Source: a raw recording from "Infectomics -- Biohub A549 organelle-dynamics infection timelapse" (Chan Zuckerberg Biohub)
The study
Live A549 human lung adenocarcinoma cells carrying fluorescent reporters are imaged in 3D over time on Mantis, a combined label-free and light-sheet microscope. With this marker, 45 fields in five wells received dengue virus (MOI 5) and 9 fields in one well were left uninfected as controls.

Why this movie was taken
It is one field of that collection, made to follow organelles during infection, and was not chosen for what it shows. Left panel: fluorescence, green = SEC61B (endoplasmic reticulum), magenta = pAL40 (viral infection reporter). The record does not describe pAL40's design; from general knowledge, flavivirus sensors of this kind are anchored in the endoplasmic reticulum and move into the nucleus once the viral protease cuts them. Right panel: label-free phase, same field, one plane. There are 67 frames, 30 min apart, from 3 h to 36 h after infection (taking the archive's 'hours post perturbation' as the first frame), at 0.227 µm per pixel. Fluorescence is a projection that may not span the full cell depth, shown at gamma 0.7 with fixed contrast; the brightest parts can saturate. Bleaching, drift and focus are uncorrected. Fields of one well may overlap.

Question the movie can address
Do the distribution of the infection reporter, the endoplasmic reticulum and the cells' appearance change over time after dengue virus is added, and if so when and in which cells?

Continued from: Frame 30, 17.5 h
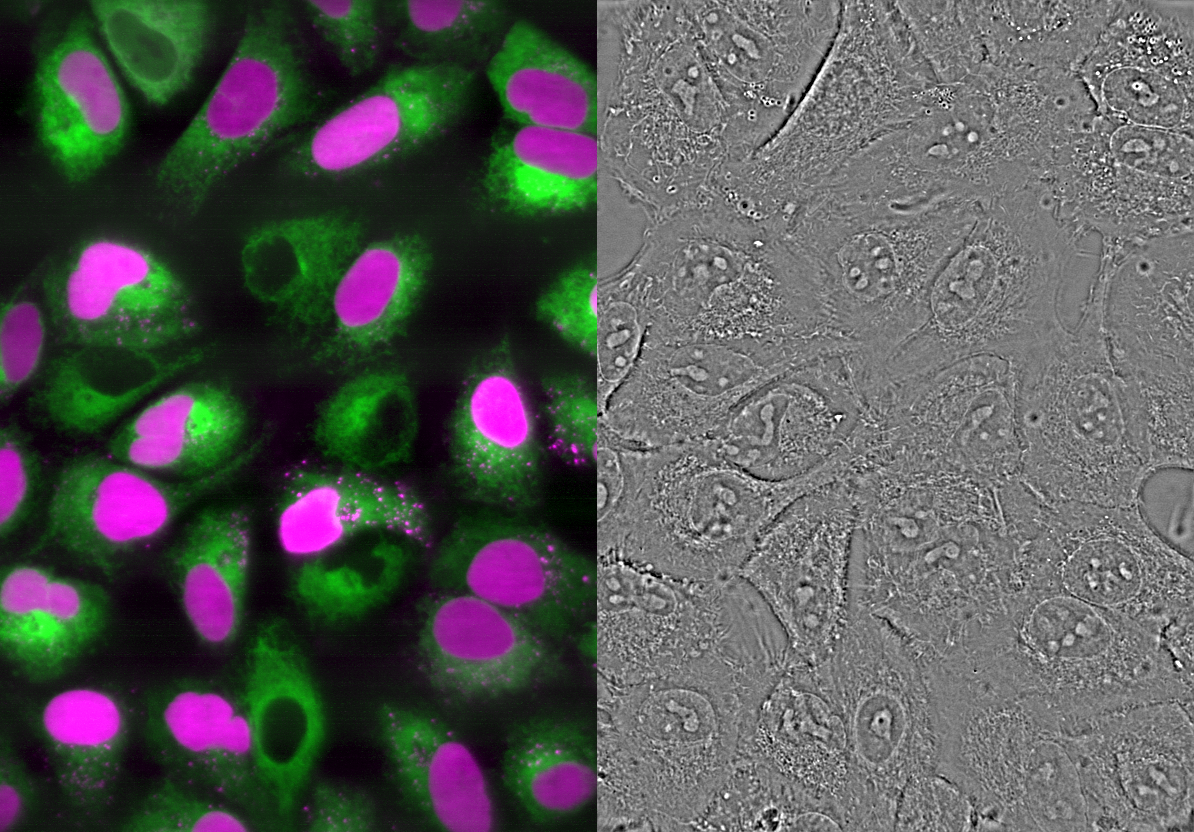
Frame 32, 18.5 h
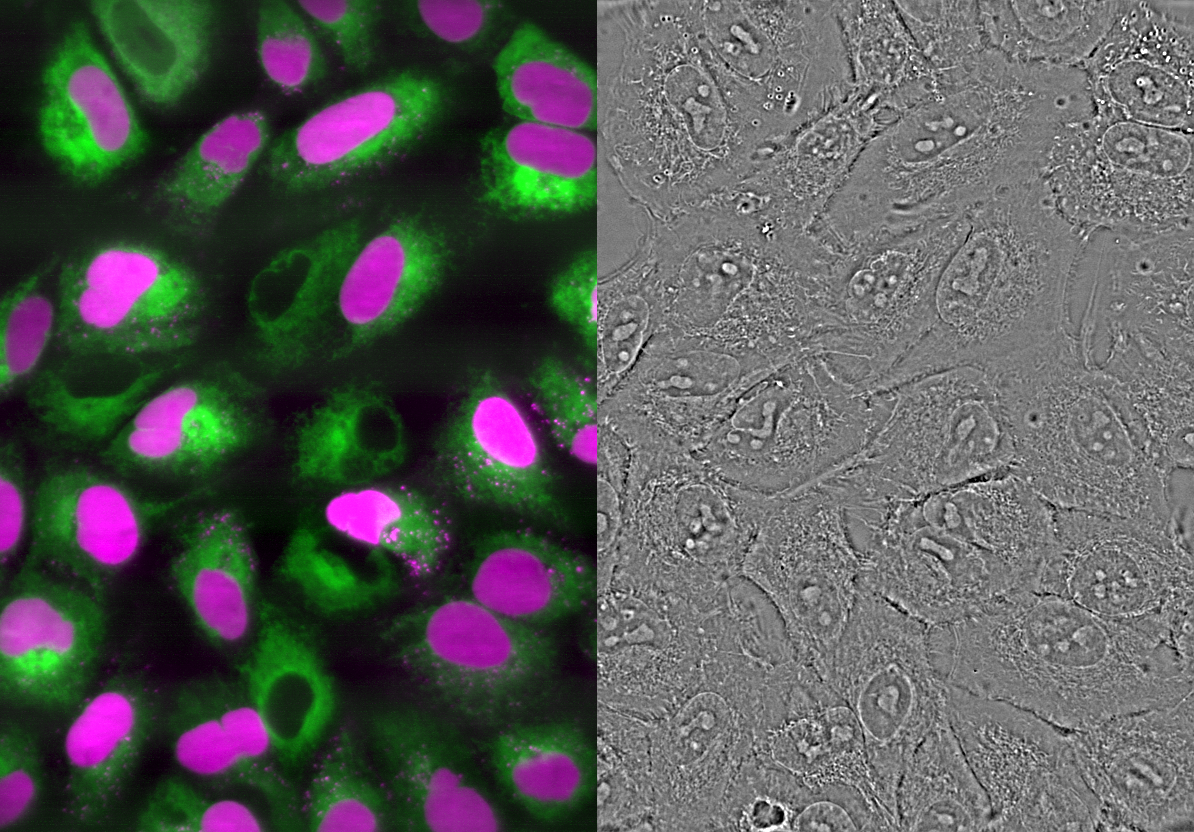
A reporter-positive cell near the top completes mitosis within the hour, so the sensor signal still coexists with a working cell cycle. At 18.0 h it is rounded on retraction fibres, with pAL40 spread through the cell but excluded from a dark central ring, probably chromosomes arranged around the spindle and seen end-on. By 18.5 h two daughters lie apart, both with pAL40 back in compact nuclei, no brighter than the mother's. This supports re-import of existing soluble sensor rather than fresh cleavage; undivided cells stay near their plateau.

Compact ER persists beside the lobed nuclei at centre-left and the left edge, though the left-edge nucleus becomes less deeply divided. The bulged lower-left nucleus changes more, becoming multilobed at 18.0 h and mainly two-lobed by 18.5 h without losing pAL40. That reversibility favours a soft, mechanically deformed nucleus over fragmentation. The elongated daughter's nucleus advances toward its puncta, which gather in its notch. The pAL40-poor nuclei remain dark, and no attached cell visibly dies.

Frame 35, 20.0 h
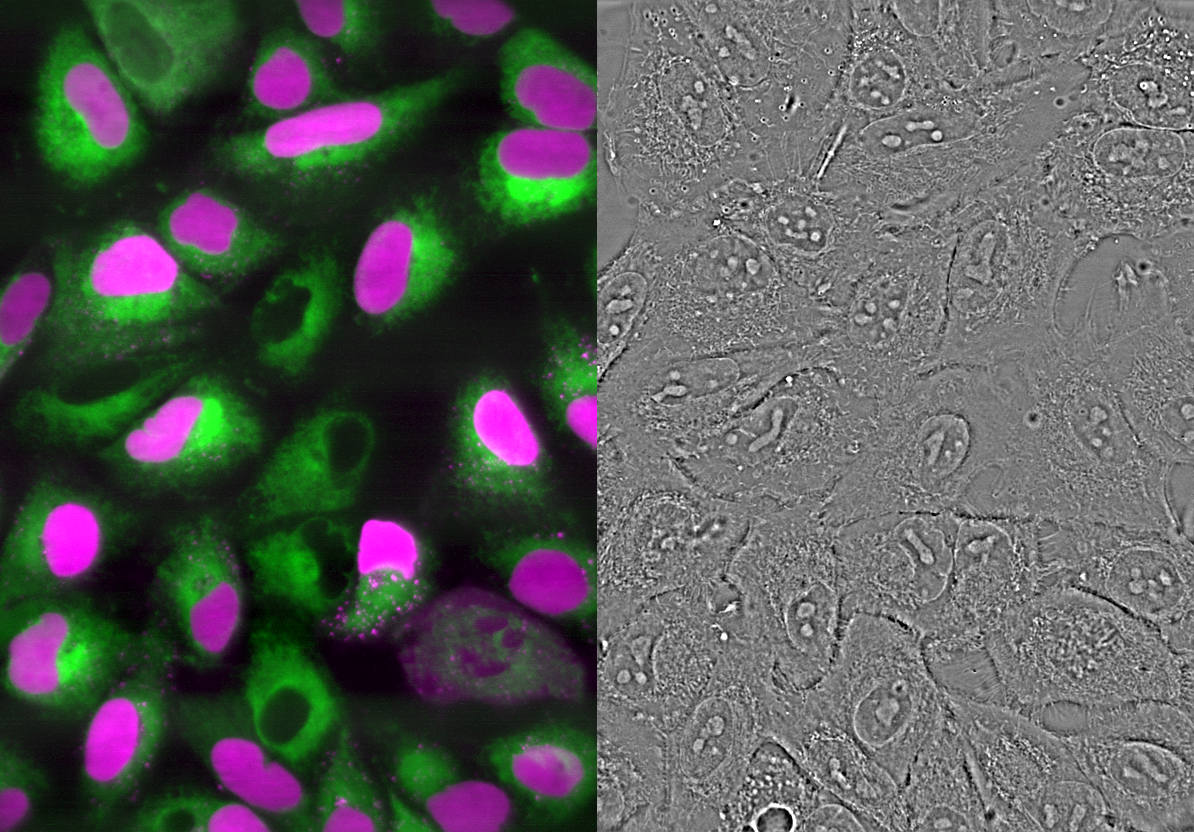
The late-responding, once haze-rich lower-right cell enters mitosis at the end of this interval. Its nuclear pAL40, about 2.5 times its 14.5 h level, is intact at 19.5 h, but by 20.0 h it has spread through the cytoplasm around dark, irregular masses, while phase shows the nuclear outline and nucleoli gone. Condensed chromosomes after envelope breakdown, probably prometaphase before full rounding, explain this better than virus-driven nuclear rupture; re-import into two daughters would confirm it. The 18.5 h daughters near the top meanwhile respread; their nuclei enlarge and brighten by roughly a fifth, so import, and perhaps fresh cleavage, continues after the first refilling.

Undivided cells stay near their sensor plateau, but ER compaction strengthens in the centre-left cell, where SEC61B condenses into a bright body in the nuclear concavity. The left-edge patch persists as it shifts around its nucleus, so both now outlast shape changes. Uninfected cells of this experiment almost never build such dense bodies, which favours viral ER remodelling, although ordinary crowding around the centrosome could contribute.

The two-lobed lower nucleus partly rejoins, again suggesting reversible deformation. The pAL40-poor nuclei stay dark.

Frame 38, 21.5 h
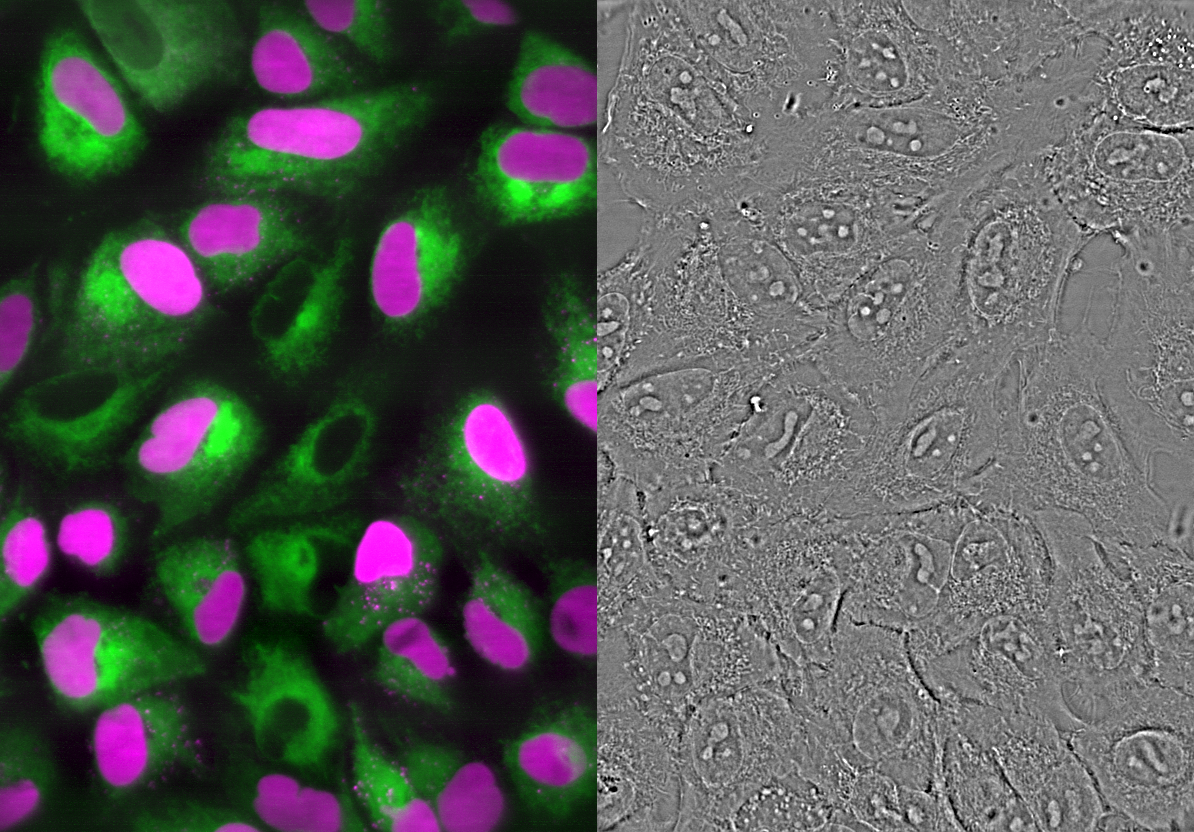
Two reporter-positive cells complete mitosis, and each returns its soluble pAL40 to the nucleus. The lower-right cell has two linked, spreading daughters by 20.5 h, confirming that its 20.0 h sensor release was mitotic envelope breakdown, not viral rupture. At first much pAL40 remains in the daughters' cytoplasm, but it is mainly nuclear by 21.0 h. The strongly positive left-edge cell follows: pAL40 spreads around its condensed chromosomes at 20.5 h, two daughters are partly refilled by 21.0 h, and their nuclei are very bright by 21.5 h. Most import thus takes roughly half an hour, whereas the earlier rise in undivided cells took hours, as gradual cleavage would. Near-saturated signal prevents judging any net gain.

The centre-left cell keeps its dense ER body, but the left-edge patch loosens and spreads. Milder gathering also appears beside a dark nucleus in a pAL40-poor cell. Such a cell may be infected yet unable to report, and uninfected fields show very few dense patches, so gathering still goes with infection across the culture without diagnosing a single cell. The pAL40-poor nuclei remain dark, and no attached cell clearly dies.

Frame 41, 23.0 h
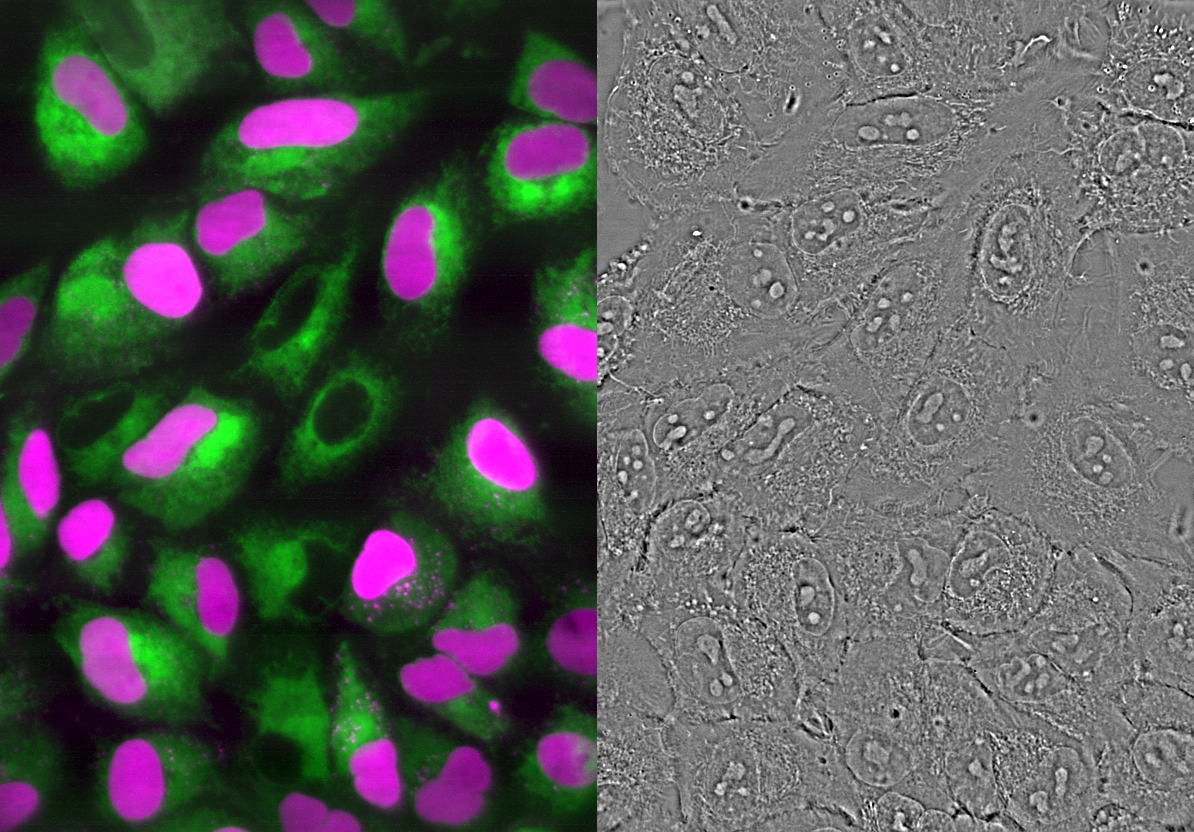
The cells are at a sensor plateau again. Nuclear pAL40 barely changes in undivided cells, while the recently divided ones move and rebuild their shape. The left-edge daughters crowd together at 22.0 h and then separate; one nucleus elongates, and the lobed nucleus of the other becomes a smoother oval by 23.0 h, consistent with post-mitotic spreading. The lower-right daughters come back into contact by 22.5 h. A small pAL40 body near one nucleus's tip lies apart from it by then, perhaps a micronucleus or an aggregate; without a DNA marker I cannot tell.

The bright, puncta-rich cell beside the pAL40-poor pair withdraws its tail, rounds its outline and scatters its puncta, suggesting lost front-rear polarity.

The centre-left cell's dense ER body loosens into a broader juxtanuclear patch, while a pAL40-poor neighbour's ER evens out as its nucleus becomes rounder. Persistence still distinguishes the first cell, but its loosening argues against irreversible viral compaction. The pAL40-poor nuclei stay dark, with no new mitosis or clear death.

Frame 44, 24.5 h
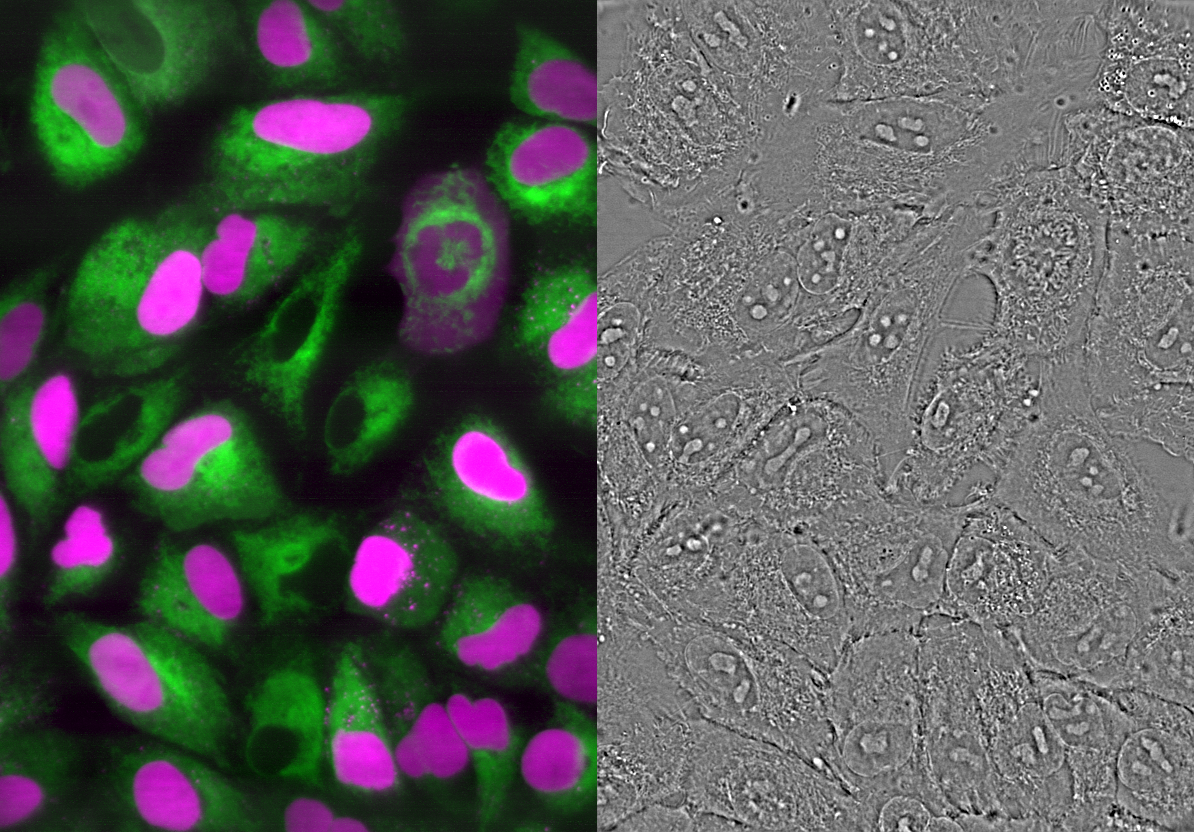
A reporter-positive cell on the upper right enters mitosis: its nucleus still holds pAL40 at 24.0 h, but by 24.5 h the sensor has flooded the cytoplasm. Phase shows a rosette of condensed material in place of nucleoli. SEC61B rings this region, with a small cluster at its centre, so this is probably prometaphase chromosomes arranged around a spindle seen end-on, though a monopolar spindle could look similar. Its organised chromosomes argue against viral nuclear rupture.

The centre-left cell's dense ER opens into a diffuse patch, so its compaction is dynamic rather than fixed; uninfected fields still show hardly any such patches. A pAL40-poor neighbour shows how quickly shape alone can move ER: as it contracts, ER spans its nucleus, apparently splitting it in two at 24.0 h, then lies beside a single oval at 24.5 h, so this was probably a fold. In contrast, the small bright nucleus at lower left becomes increasingly lobed as its cell stays compact, without losing pAL40. Undivided cells otherwise remain at their sensor plateau, pAL40-poor nuclei stay dark, and no death is clear.

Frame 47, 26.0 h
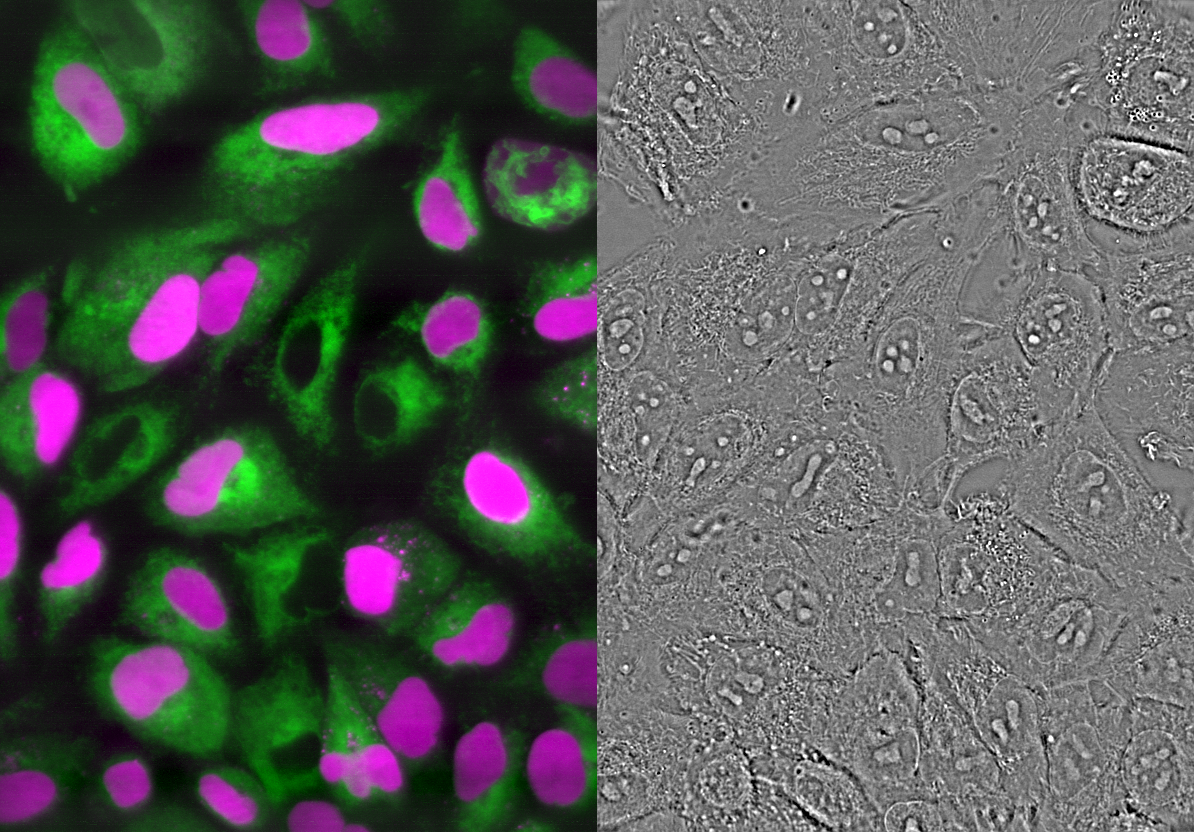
Division still runs normally in reporter-positive cells. The upper-right cell seen in prometaphase at 24.5 h rounds by 25.0 h, with separated chromosome plates in phase, and is two daughters by 25.5 h with pAL40 already nuclear. Its rosette was therefore a bipolar spindle in the making, not a monopolar one. A lower-left cell follows half an hour behind: sensor released at 25.0 h, plates parted at 25.5 h, two small refilled nuclei at 26.0 h.

The first dividing cell's upper-right neighbour has now rounded too, with sensor outside its nucleus, clumped SEC61B and irregular masses in phase. Mitotic entry is likeliest, but early injury is possible until it divides.

The centre-left cell's ER condenses again in its nuclear concavity, so its 24.5 h loosening was a fluctuation around a persistent patch, of a kind common in infected fields and rare in uninfected ones. The lower-left lobed nucleus elongates and smooths, while the wedge-shaped, puncta-rich cell's nucleus becomes multilobed without visible mitosis, perhaps squeezed by a neighbour. pAL40-poor nuclei stay dark.

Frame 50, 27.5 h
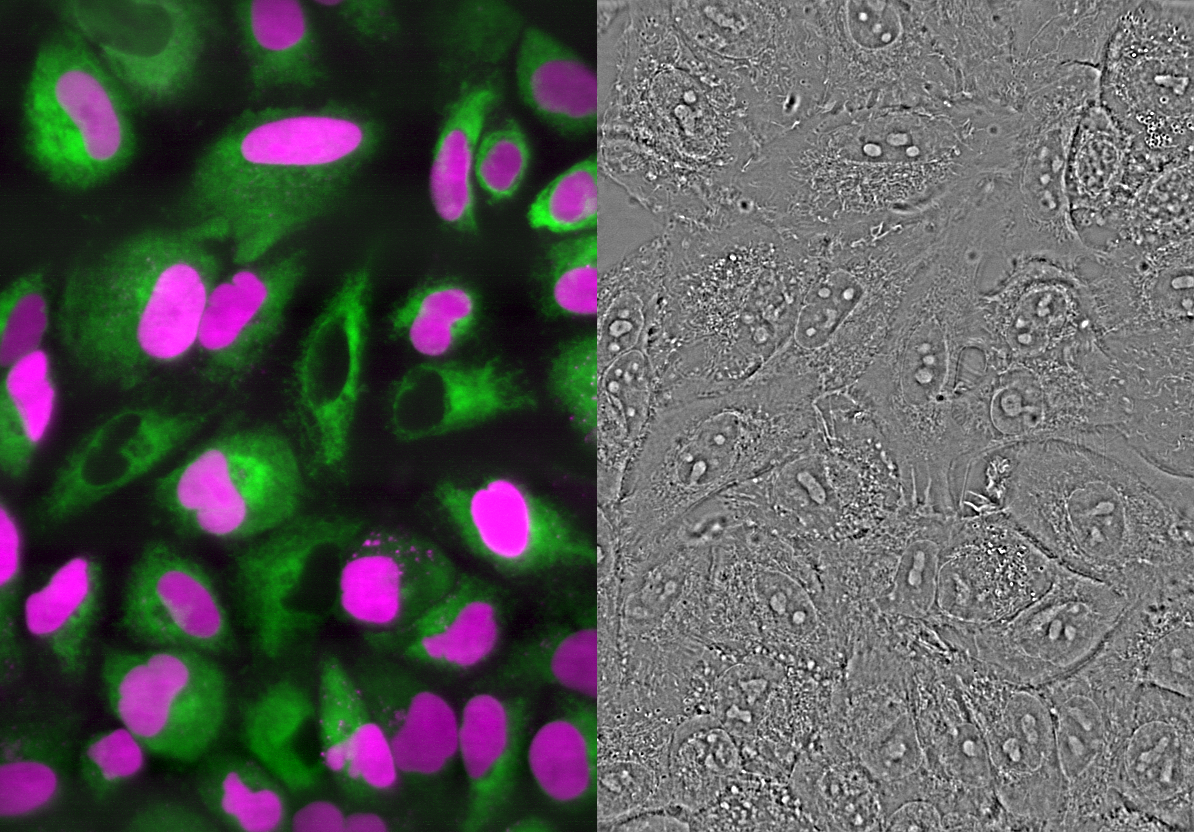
The rounded upper-right cell completes mitosis, settling the doubt left at 26.0 h: it was dividing, not injured. By 27.0 h it is two daughters with pAL40 returning to small nuclei, and by 27.5 h both nuclei are compact and refilled. Its SEC61B-rich ER had gathered into dense clumps mostly on one side at 26.5 h, and one daughter emerges with brighter SEC61B, so ER was probably shared unequally, although cell thickness could exaggerate the difference. Whether virus contributed to the clumping cannot be told from one cell.

The reporter-positive cell just above the rightmost central pAL40-poor cell develops a nuclear notch that deepens until the nucleus is two-lobed, with ER in the cleft and no mitosis. Its pAL40-poor neighbour also gains an envelope infolding as its ER extends to one side, so nuclear folding is not tied to sensor activation and fits mechanical deformation. The wedge-shaped cell's nucleus partly consolidates again. Undivided cells hold their sensor plateau, pAL40-poor nuclei stay dark, and no death is clear.

